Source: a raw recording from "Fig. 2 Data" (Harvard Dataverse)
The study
The project measures fluorescent protein maturation time in living cells. In this experiment (2014-02-16), bacteria (E. coli, inferred) were imaged in linear tracks of an agarose microfluidic chip shared by three strains: mut1 and mut2 (inferred GFPmut1 and GFPmut2) and MG (inferred non-fluorescent MG1655 parent, autofluorescence control).

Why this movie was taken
It is one of 20 tracks the authors cropped from 5 fields, here mut1, track 4 of field 5. The track is 100 µm long and 1.2 µm deep, with flow gutters at its ends (layout inferred). Medium is M9-based, logged temperature 34.5 (°C inferred), 40x objective; promoter not recorded. Top panel: phase contrast (cells dark). Bottom: GFP-channel fluorescence, same place and time (bright = more, including autofluorescence). 300 frames, one every 3 min (minutes inferred), 0 to 897 min; 0.099 µm per pixel (scale inferred). No stimulus or medium switch is recorded. Fluorescence is smoothed and background-subtracted per frame, with fixed contrast and no bleaching correction; uneven glow can remain. Loose cells outside the track may be another strain.

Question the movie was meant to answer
How do growth, division and GFP-channel brightness of individual cells in the track behave over time? The specific purpose of this track is not stated.

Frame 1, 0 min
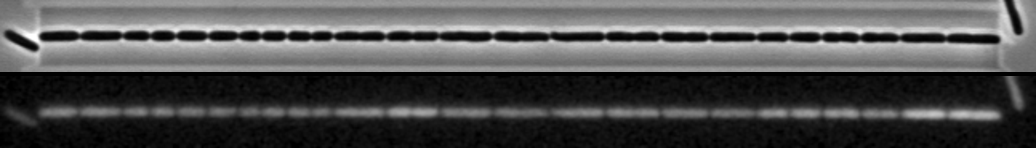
The track holds a single file of about two dozen rod-shaped bacteria, probably *E. coli* making GFPmut1, packed end to end along nearly its whole length. Each rod normally elongates by inserting new wall along its sides, then builds a septum at midcell and splits into two sisters. Because the channel is about one cell wide, growth anywhere should push neighbours toward the open ends, where flow in the gutters can carry them off. Medium probably reaches the cells through the agarose.

GFP glows only after it folds and its chromophore cyclizes and is oxidized by oxygen. A cell's brightness therefore reflects synthesis and maturation set against dilution by growth. With no recorded switch, the movie can test whether growth and brightness hold steady across generations.

The population already looks like an unsynchronized, growing one: cells range from about 2 to 5 µm, and several short neighbours of matching length are probably recent sisters. All track cells are fluorescent but unequal, and the brightest sit in adjacent pairs, as expected if sisters inherit similar protein pools; autofluorescence contributes an unknown share. The two loose cells beyond the track ends are dimmer, the left one most clearly, and could belong to another strain. One frame cannot show growth rate.

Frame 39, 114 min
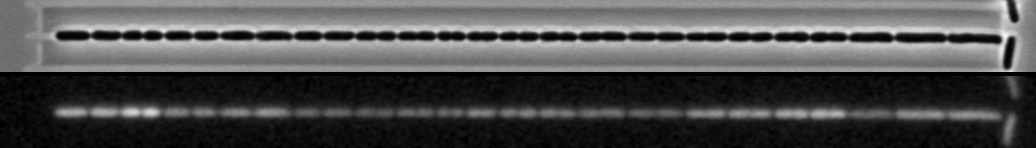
The file is growing steadily and behaves mainly as a one-way conveyor. The cell at the right end keeps its place while its neighbours are carried left, so most surplus cells leave at the left, the main exit. The right end is restricted rather than sealed: the end cell splits by 6 min, one daughter pokes into the gutter at 9 min and is gone by 12 min, and its sister holds the end from then on. No other cell leaves there by 114 min.

From about 57 min, a recognizable bright group moves from the middle to the main exit, covering more ground per interval the farther it lies from the fixed end. This fits every cell behind it elongating, and its distance grows about 2.6-fold by 114 min, implying a doubling time near 40 min, against about 35 min in the first hour. Division keeps pace, since the crowded file still contains short sister-sized cells.

GFP is less steady than growth. The right-end lineage dims by about 57 min and partly recovers, while the travelling group becomes brightest. Uniform bleaching cannot explain both; fluctuating synthesis against dilution, with daughters inheriting GFP, probably does. The turnover of loose gutter cells suggests flow rather than track output.

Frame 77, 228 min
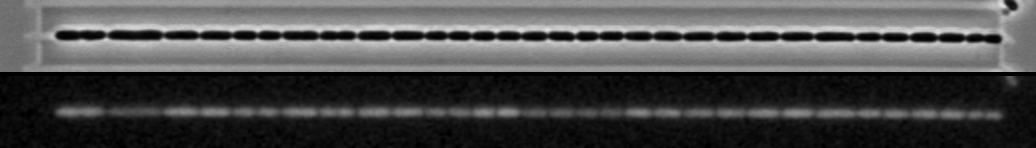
The file still grows at its earlier pace, but one cell has uncoupled from its neighbours. This dim cell, third from the restricted end at 114 min, is carried almost to the main exit by 228 min. Its distance from that end rises about 6.7-fold, a doubling time near 42 min for the cells behind it. The terminal cell splits by about 183 min and again by about 228 min, which agrees.

The dim cell itself lengthens only from just under 5 to just under 6 µm, about 1.2-fold in 114 min, and never visibly divides. It stays dark in phase, so it has probably not lysed; low biosynthesis or damage could explain both slow growth and weak GFP. Slow dilution should otherwise favour brightness. Low signal alone does not arrest growth, since another dim lineage goes from two cells to four by 228 min.

The bright pair's descendants form a bright block, then dim, so expression states last only a few generations. The restricted end loses no cell in this interval, even with an empty gutter beside it from about 210 min, so gutter cells alone do not hold it shut.

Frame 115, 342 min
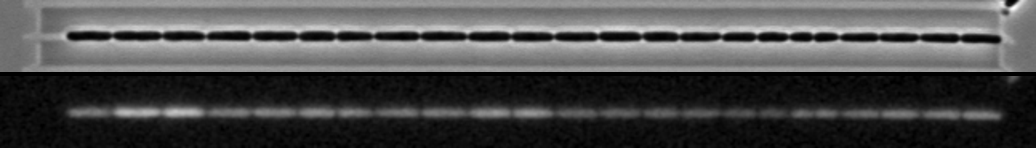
The file still grows exponentially and divides in waves shared among relatives, while two sister cells break away from that pattern. The doubling time shortens from about 40 min early in this interval to about 34 min later. Cell number falls from about 31 to near 20 at 321 min, jumps to about 27 by 327, and is back near 23 at 342, so the long cells now seen, near 4 µm on average, lie between division waves. Almost the whole file descends from about four cells at the restricted end at 228 min, which can explain the shared timing.

The two sisters, both bright, were born near 207 min at about 2.5 µm. One elongates to over 8 µm by 285 min without dividing, then splits off-centre by about 294 min into pieces of roughly 2.4 and 7 µm. The other nearly stops elongating at about 4 µm from 234 min, is still under 5 µm at 303 min and never visibly divides. The long cell keeps its GFP level while growing, so it is still synthesizing protein; the stalled one dilutes its GFP little. In the SOS response, SulA blocks FtsZ assembly and cells become filamentous [PMC8123628], but that is untested here and would not by itself explain the stalled sister.

The slow, dim cell exits by 234 min. The dim lineage keeps dividing until it leaves. At the restricted end, GFP falls, then recovers by 324 min, again arguing against cumulative bleaching.

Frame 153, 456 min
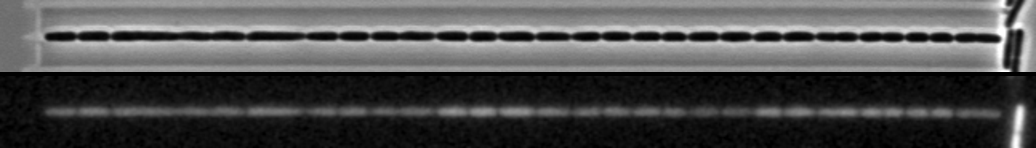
Division keeps pace with growth in waves shared among relatives, and the restricted end releases a cell. The end cell slides into the gutter from 348 min and constricts at the mouth by 357 min, when the joined pair is about 6 µm long. The outer daughter is gone by 360 min, and its sister, about 3 µm long, now holds the end. Growth can therefore expel cells at both ends, although most leave by the main exit.

By 360 min the roughly 23 long cells have become about 27 shorter ones, against a lasting shift to larger division size. The cells nearest the restricted end then cycle nearly in step: about 3 µm at 360 min, 5 µm at 384, split by about 387 and again by 417. That implies a cycle near 30 min, slightly shorter than the length doubling of 32 to 35 min, so newborns become shorter. Synchrony is loosening: at 456 min the terminal cell is still long beside newly divided neighbours.

At this pace the present file descends from roughly the last two or three cells at 342 min. Brighter and dimmer groups nevertheless re-emerge among these close relatives, probably through fluctuating expression, inheritance and dilution rather than fixed differences.

Some passing gutter cells are almost dark in the GFP channel, so autofluorescence probably contributes little to track-cell signal. The much brighter gutter cells may be another strain, perhaps mut2.

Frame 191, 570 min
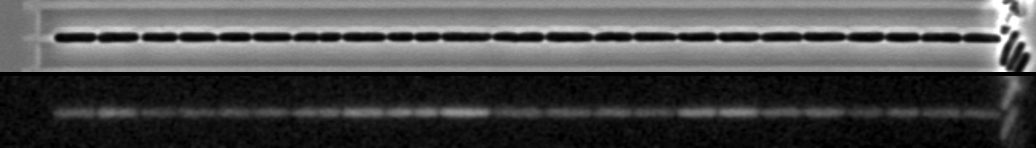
The file remains in balanced growth, while GFP states keep arising and being flushed out. Recognizable groups move away from the restricted end with doubling times of about 30 to 36 min, matching the previous interval. The terminal cell, long at 456 min, splits by 462 min. Its outer daughter grows to about 4.5 µm, pushes into the gutter from 477 min and is gone by 486; the sister takes over the end and splits in turn by about 492 min. At the main mouth, a cell protrudes at 552 min with a gap behind it and is gone by 570 min, so exit at either end probably is by push from growth, then removal by flow.

At this rate, today's file descends from roughly the last two or three cells at 456 min, and the bright groups seen then have left. One bright block traces back to an apparently ordinary cell near the restricted end at 513 min, which becomes a pair by 531 and about four relatives by 552 min. A second forms from one cell that splits into two bright sisters by 570 min. Fluctuating synthesis in a mother, inherited by daughters, fits best. Shared division timing persists partly: the count swings between about 23 and 29.

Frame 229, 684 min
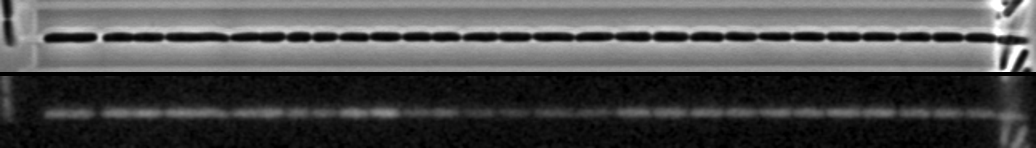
Growth and division stay balanced, and the restricted end releases cells by a repeatable sequence. From about 573 min the terminal cell, near 4 µm, pushes its tip into the gutter; a waist forms at the mouth by about 579 min, and the outer daughter stays in line until 588 and is gone by 591. The same begins at 672 min with a terminal cell of about 4.5 µm, and its outer daughter still protrudes at 684 min. In both cases the tip extends from the terminal cell before the waist appears, and both halves are similarly dim in GFP, so the protruding cell is a daughter rather than a lodged gutter cell. After the first loss the inner sister, about 3 µm, regrows past 4 µm by 609 min and takes over the end. The barrier is probably a narrow mouth, pressure from gutter cells or opposing flow.

A dim block and a bright one travel toward the main exit, doubling their distance in about 32 to 35 min. One moderately bright cell at 666 min becomes a bright pair by 684, again fitting GFP inheritance.

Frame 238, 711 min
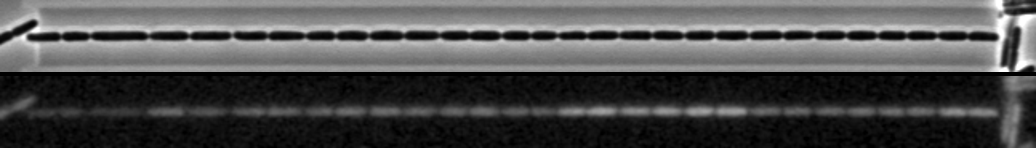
The file is still growing exponentially, and a division wave among close relatives lets cell number catch up with length. The dim block moves from the middle to the main exit with a doubling time near 31 min, and the bright pair ahead of it is gone by 708 min. The occupied track holds about 22 long cells at 696 min, but about 29 shorter ones by 711.

In one lineage, three adjacent, moderately bright cells lengthen, constrict by about 702 min and become six by 708. They grow brighter despite nearly doubling in length, so GFP synthesis and maturation have outpaced dilution.

At the restricted end, the protruding cell is gone by 687 min. The cell left inside grows from about 3.5 to 5 µm and splits by 708, as expected of a newborn sister. It brightens well above the next neighbour between 690 and 711 min and passes this to both daughters, so a new bright state arises in the cells that hold this end. Neither daughter is pushed out yet; gutter cells lying across that mouth might hinder exit, but this is a guess.

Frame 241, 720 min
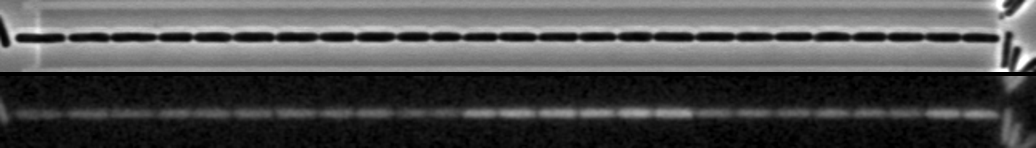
The cells are now in the elongation phase after the division wave: they lengthen together, but none visibly completes a split. Cell number falls from about 29 to 25, and the four lost through the main exit account for all of it. The bright block stays six cells while moving outward with a doubling time near 32 min. Each member grows about 1.2-fold without obvious dimming, so GFP production still roughly offsets dilution.

Exit is more abrupt than steady growth would give. Between 711 and 714 min the three front, dim cells leave together, opening a gap of about 5 µm inside the mouth; growth refills it by 717. Growth alone would only have brought the third cell to the mouth, so flow probably pulled it out, perhaps still attached to its neighbours. The moderately bright cell behind them is gone by 720.

The leaky end loses no cell. Its terminal cell lengthens from about 2.8 to 3.3 µm, consistent with a recent division.

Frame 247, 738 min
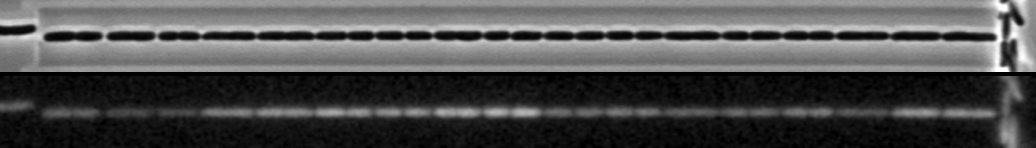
The cells have gone from elongating together into another partly synchronous division wave, about one cycle after the 702 to 711 min wave. The bright block moves outward with a doubling time still near 31 min. Splits gather from about 729 min on: of roughly 17 cells that stay in the track, about ten have divided or nearly so by 738, giving about 27 cells even though eight others left through the main exit.

Relatives are not locked in step. The six bright cells have become about nine, and the undivided members are long. The bright pair at the leaky end also lengthens, its terminal cell from about 3.5 to 5 µm, without splitting. Since earlier losses there followed division, its retention does not yet test whether gutter cells obstruct that mouth.

The block lengthens nearly 1.5-fold without obvious dimming, so GFP synthesis and maturation still offset dilution. A brief gap ahead of it at 735 min suggests flow tugs on several outer cells at once.

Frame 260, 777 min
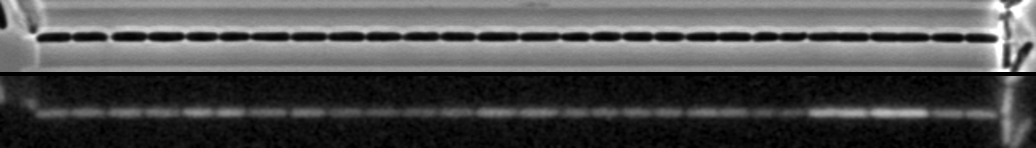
The file keeps growing at its earlier pace, and the restricted end again replaces its terminal cell with a sister. The terminal cell divides by 747 min, and both daughters lengthen. The outer daughter pushes into the gutter from 756 min and by 768 is gone; its sister, about 5 µm long, splits by 771 into two cells that now hold the end. This exit comes about 20 min after the division that produced the pair. It coincides with gutter cells parting, consistent with their blocking the mouth.

The similarly bright pair beside that mouth diverges. The inner cell brightens from 744 min and delays division, reaching about 8 µm by 756 min before it splits at 759. Its two daughters inherit the bright state and are now the brightest cells in the file, about 6 µm each, constricting but undivided. The outer cell's descendants dim, probably because synthesis differed between the two cells.

The older bright block reaches the main exit with a doubling time of 31 to 33 min and is lost. Behind it, cells lengthen until about 756 to 765 min, then many split by 771, roughly one cycle after the previous wave.

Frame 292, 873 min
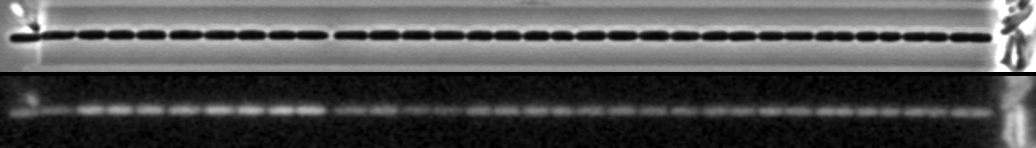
A change of lineage at the restricted end and a reversal of GFP states now shape the whole file. The terminal cell protrudes at 792 min and is gone by 795. Its dim sister divides by 804, and both daughters are lost at that end by 813, leaving a member of the adjacent bright lineage as terminal. That cell splits by 816, its outer daughter protrudes and is gone by 822, and the inner one holds the end. Lineage replacement can therefore remove more than one sister.

Almost all cells now in the track trace to four neighbours at 777 min. The bright pair becomes four by 780 and about eight by 816; the descendants then dim to ordinary levels, and in one branch GFP falls to roughly 40% in 90 min, less than dilution alone would give, so synthesis dropped without stopping. Beside the bright pair, two similarly dim short sisters, split at 774, diverge: one stays faint until about 830 min and then partly recovers, while the other brightens from about 795 min, becomes two by 810, four by 840 and eight by 873. These stay the brightest despite diluting growth, so synthesis probably rose in one sister.

Growth holds, with doubling times near 30 to 35 min. Division waves around 805, 840 and 870 min, with longer cells between, show relatives still sharing division timing.

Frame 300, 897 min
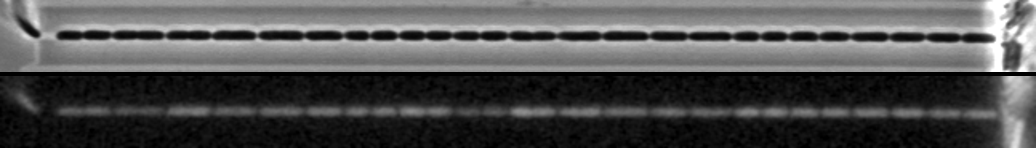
The file ends still growing steadily, with GFP states turning over as their carriers are pushed out. The brightest block loses cells through the main exit from 876 min on, the last by 894, so its loss is mainly export, perhaps with slight dimming first. Just behind it, an ordinary cell brightens by nearly half from 873 to 888 min, splits by 891 and has also left by 897.

Faint cells grow no slower. A dim pair behind the block lengthens roughly 1.3-fold by 888 min; one member has split by 894, while the other passes 5 µm with its division still incomplete at 897. They descend from a bright cell of 90 min earlier, and they stay faint without an obvious growth cost. The pair's outward movement gives a doubling time near 36 min, close to earlier rates.

Cell number falls from about 31 to 26 during elongation, then splits resume by 894 min, about when the next wave is due. The restricted end loses no cell: its terminal cell divides by 879, and the daughter left at the end lengthens from about 2.5 to just over 3 µm without protruding.

Over 15 hours, growth was sustained while expression fluctuated. Without a block on synthesis, this movie cannot separate GFP maturation from production and dilution.

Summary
The track works as a growth-driven conveyor. Each rod elongates and divides, pushing its neighbours mostly toward the main exit, where flow probably removes them. Only cells near the opposite, restricted end leave lasting descendants: every cell present at 897 min traces back to the cell that held that end at 0 min.

From 0 to 897 min the file stayed nearly full. The doubling time was about 35 min in the first hour, 40 to 46 min from about 60 to 285 min, then 31 to 35 min, lengthening to about 37 min in the last 40 min. Cell number swung between roughly 20 and 33 because related cells partly shared division timing, with clear waves near 324, 387, 415, 705, 735, 771, 805 and 840 min. The restricted end was leaky throughout: cells protruded and were lost there after 9, 357, 483, 588, 684, 765, 792 and 819 min, and two more left by 813. A sister usually took over; by 813 min a neighbouring lineage had.

GFP brightness formed family blocks that arose, passed to daughters, faded or were exported within a few generations. Fluctuating synthesis, inheritance and dilution probably explain this. One slow, dim cell crossed the file without visibly dividing and left by 234 min.

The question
The movie answers this largely. Groups move outward as sustained exponential growth predicts, and division keeps pace: about 450 complete cycles can be followed, with a median near 30 min (middle half 27 to 36 min, timed to 3 min), slightly longer in the first four hours.

Brightness is clearly heterogeneous, inherited and reversible (342, 738, 873 min). Brighter cells grew no faster or slower than dimmer ones. Mean signal fell to about half by 630 min, then recovered to about 80% of its start. Two neighbouring mut1 tracks declined without such a recovery, and a non-fluorescent MG track stayed low and fell by about a quarter, so bleaching or illumination drift may contribute while lineage fluctuations add the rest. The MG level is about an eighth to a quarter of the signal here. Without a synthesis block, maturation time cannot be extracted.

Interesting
Two dim sisters at 777 min gave a faint lineage, which partly recovered after 830 min, and a bright one, which reached eight cells by 873 min. This suggests transient promoter activity or unequal plasmid inheritance. I am sure of the divergence, not its cause. A second reporter from the same promoter, compared between chromosomal and plasmid copies, would test it.

Two bright sisters born near 207 min took opposite paths. One exceeded 8 µm by 285 min, then divided off-centre by about 294 min into 2.4 and 7 µm pieces; the other nearly stopped elongating at 4 to 5 µm and never divided before leaving. SulA made in the SOS response blocks FtsZ assembly [PMC8123628], so shared DNA damage is one guess, but it would not by itself stall growth. An SOS reporter with labelled FtsZ, repeated in a *sulA* mutant, would test it.

A dim cell lengthened only from about 5 to 6 µm between 114 and 228 min while its neighbours kept growing. It could be damaged, aged or persister-like. In other work, protein aggregates slow growth according to the share of the cell they occupy [PMC12802146]. The slow growth is clear, the state unknown. Membrane-potential or aggregate reporters, and antibiotic challenge, could distinguish these.

Neighbouring mut1 tracks show how much the ends matter: in one, cells move outward from mid-track to both exits for the whole movie. Here the founder sat against one mouth instead, so resistance at that end probably decides which cell becomes the ancestor. Repeating the run with that gutter kept clear would test this.

